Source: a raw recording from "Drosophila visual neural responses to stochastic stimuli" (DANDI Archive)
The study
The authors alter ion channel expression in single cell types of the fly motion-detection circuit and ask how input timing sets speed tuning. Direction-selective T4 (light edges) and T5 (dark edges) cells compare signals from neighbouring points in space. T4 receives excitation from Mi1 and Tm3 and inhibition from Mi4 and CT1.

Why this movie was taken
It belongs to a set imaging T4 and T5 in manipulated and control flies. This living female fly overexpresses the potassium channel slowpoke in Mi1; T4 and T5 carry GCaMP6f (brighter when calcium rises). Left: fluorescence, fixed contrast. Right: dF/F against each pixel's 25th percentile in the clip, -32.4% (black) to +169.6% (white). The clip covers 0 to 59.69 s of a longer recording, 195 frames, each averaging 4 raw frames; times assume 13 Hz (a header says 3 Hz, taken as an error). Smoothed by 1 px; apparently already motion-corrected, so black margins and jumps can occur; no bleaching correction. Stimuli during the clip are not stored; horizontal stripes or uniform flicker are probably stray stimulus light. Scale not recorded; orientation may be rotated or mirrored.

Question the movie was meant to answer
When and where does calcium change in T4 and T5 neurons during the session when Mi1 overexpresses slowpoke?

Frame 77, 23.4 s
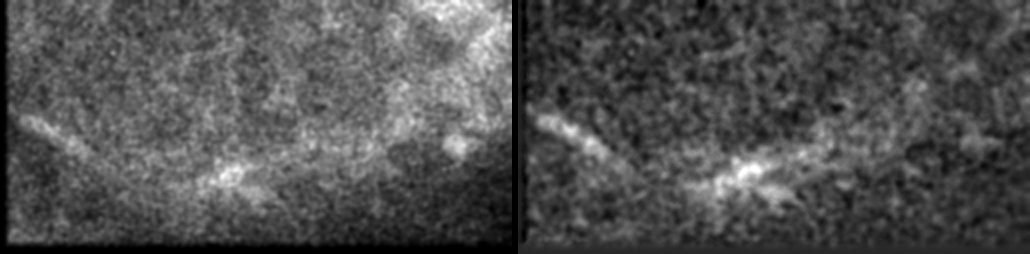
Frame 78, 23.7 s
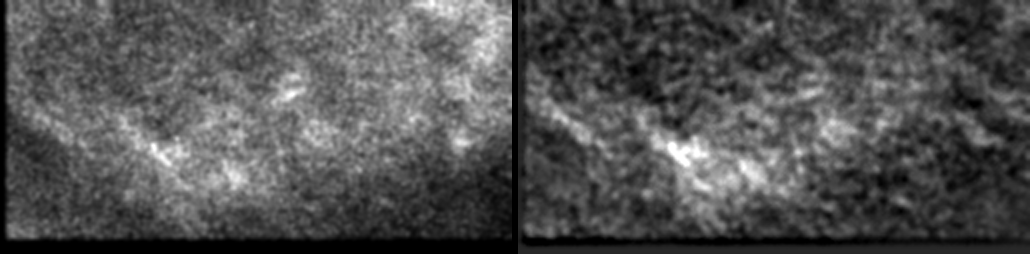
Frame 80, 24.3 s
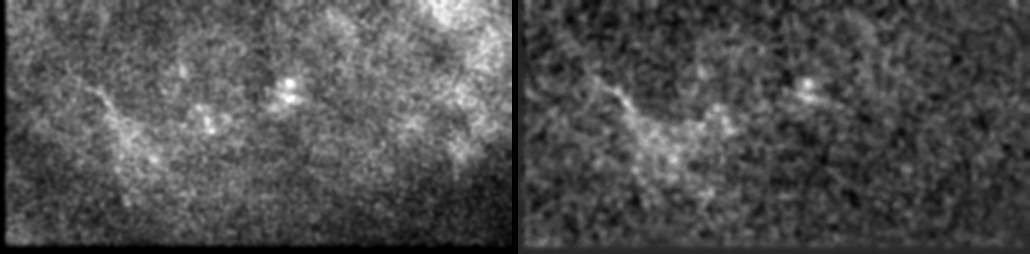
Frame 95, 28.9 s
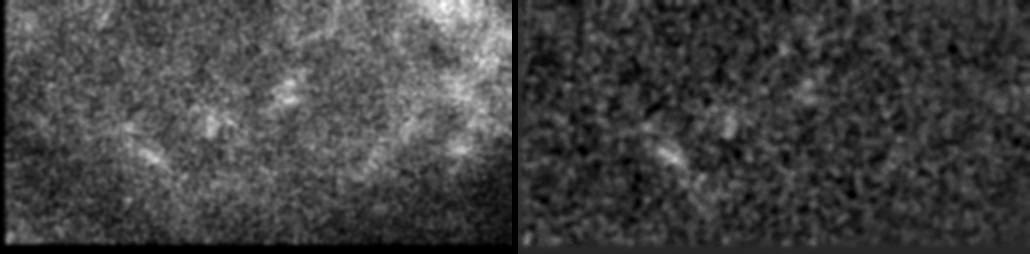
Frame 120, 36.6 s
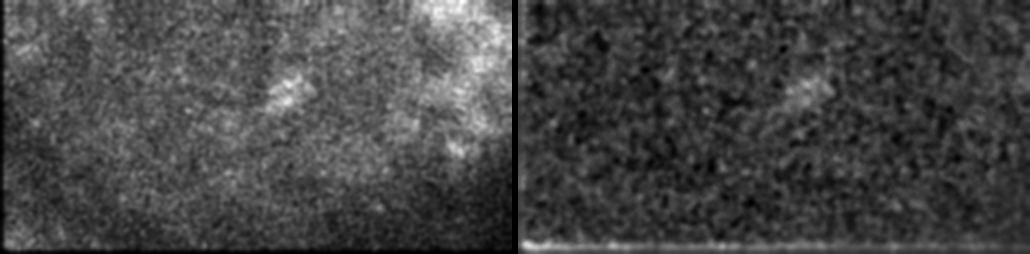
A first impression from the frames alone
Presumed dark-edge responses leave calcium tails of several seconds; presumed light-edge responses end within about a second. Frames and notes: after the second and fourth responses the straight process stays visible for about five seconds (about 24 to 29 s and 46.2 to about 51.7 s) and the deep site stays high for seconds. After the first and third responses the field is near rest by 12.9 s and 35.4 s. Stray light in five other flies suggests the second and fourth are dark edges and the others light edges. Inference: the tail could belong to T5 or to a stimulus held on screen, while T4 output ends early. A shortened T4 response would fit extra slowpoke making Mi1 more transient, but two events of each kind in one fly cannot show it, and the fifth response is cut off by the end of the clip.

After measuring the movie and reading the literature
One thin process stays bright after dark edges
In one fly, one thin nerve process stayed bright for several seconds after two events that were probably dark edges, while most other responding sites, here and in five other flies, faded within about a second after either kind of edge.

T4 and T5 report moving light and dark edges. The first reader proposed that dark-edge responses have long calcium tails and light-edge responses, perhaps shortened by slowpoke in Mi1, end quickly. The stimulus file and cell-specific drivers are unavailable, so polarity, cell type and the channel's role are untested here.

One straight process at the neuropil edge does show a tail, in 2 of 2 presumed dark events in this one fly. It rises 75% and 90% and takes 5.8 and 3.7 s to fall to 20% of peak. Of 166 tiles that answer both dark events, 22 keep a tail after both, and 21 of them lie on this process. A tail shared by T5 cells should be far more widespread.

Measurements against even this narrow reading: the decay constants differ, 7.5 and 2.8 s; the signal correlates with image shift; regressing shift out leaves 129 of 167 units of the first tail but 55 of 113 of the second; and the process also rises without a dark event, up to 50% at 32.9-34.5 s. Fixed landmarks do not follow it, and the tail is present without registration.

The rest of the claim fails. The deep site is active from about 16 s regardless of the events. The process barely answers the first event and only ramps before the third, so its light and dark decays cannot be compared. A bottom spot halves within 0.6 s after all four completed events.

In five other flies, stray light makes the polarity plausible, but 0 of 5 show a field-wide asymmetry. Median half-decay is 0.31-0.62 s for both polarities, controls included, apart from one event spoiled by cropped frames. Brief light responses therefore need no slowpoke.

I first read the process as dark-locked. That test fails in this fly after shift regression (52 of 176 shifts as large); a site in a second slowpoke fly passes (2 of 176), but it was picked as the field maximum.

Data handling: averaging four frames (0.31 s) cannot make a tail of seconds, and I measured fluorescence, not the percentile-based panel. One imaging plane cannot exclude focus change. The excerpt is 6% of the recording, so two dark events are a small sample, and absolute times rest on the assumed 13 Hz.

The nearest paper opened, PMC8371135, reports sustained OFF responses in Tm9, an input to T5; what is left is one unidentified slow process. The source paper could not be opened. Averaging this process over all edges of the full recording would settle it.

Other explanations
1. Ongoing activity of one process that coincided with the dark events (about 0.25). For: excursions at 2.5-3.1, 8.3, 9.5 and 32.9-34.5 s; the deep site is plainly active on its own. Against: its two largest and longest rises fall on the two field-wide presumed dark responses.
2. Stimulus duration (about 0.15). For: stray light in other flies keeps falling until about 26 and 50 s, so the dark edge may still be crossing during much of the tail. Against: most other sites decay in about 1 s; the first tail lasts to about 29.5 s.
3. Focus or tissue movement (about 0.1). For: shifts up to 8 px at event 4 and loss of half the second tail on shift regression. Against: mean shift under 0.4 px during the first tail; the tail is present unregistered; landmarks do not follow. Movement along z was not measurable.
4. General T5-long/T4-short difference, or slowpoke-shortened T4, as first proposed (about 0.05). Against: 144 of 166 dark-responding tiles in this fly have no tail. Median half-decay in the other flies is 0.31-0.62 s for both polarities, excluding the cropped-frame event (1.54 s), and light responses in both controls are equally brief. For, weakly: in the Tm3 control dark residuals at 3 s are slightly higher (0.05 against 0.00), and in this fly the whole-field tile medians are 0.21 and 0.18 after dark against 0.02 and 0.05 after light, though this pool includes the process.

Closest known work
Nearest: PMC8371135 (opened). Tm9, a main T5 input, responds to full-field OFF flashes with sustained kinetics, Tm4 transiently; Tm9 calcium falls at ON, and Tm9 properties transfer to T5. Same: a prolonged OFF response. Differs: known flashes, identified Tm9 cells. Left as new: only that one T4/T5-labelled process in one fly outlasts its neighbours after presumed dark edges.
PMC13211874 (opened): GCaMP6f in T4/T5 terminals during ON/OFF steps and edges; decay measured for T4 flash responses with C2/C3 blocked. No dark-edge tail in the passages read.
PMC6917495 (opened): T5 voltage responses to moving bars have dynamics similar to T4, with rapid depolarisation decay at stimulus offset; argues against a generally long T5 output, but is voltage.
PMC5582866 (opened): ON and OFF edges give similar direction selectivity; decay not discussed in the passages read.

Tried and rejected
Field-wide dark/light decay difference in five other movies: none. The long first dark response in rec_15983229 (1.54 s) was rejected as a cropped-frame artefact. Deep-site tail rejected. Search for sites elevated late after both dark events (rec_15983229 on the second only): main process scores 141; rec_15983229 329 and rec_15982990 93, both same genotype; Tm3-RNAi and controls at most 66, mostly slow drift. The 329 site is at the image edge and rises from about 34 s, before the event. Dark-locked brightness in the main process: fails shift regression.

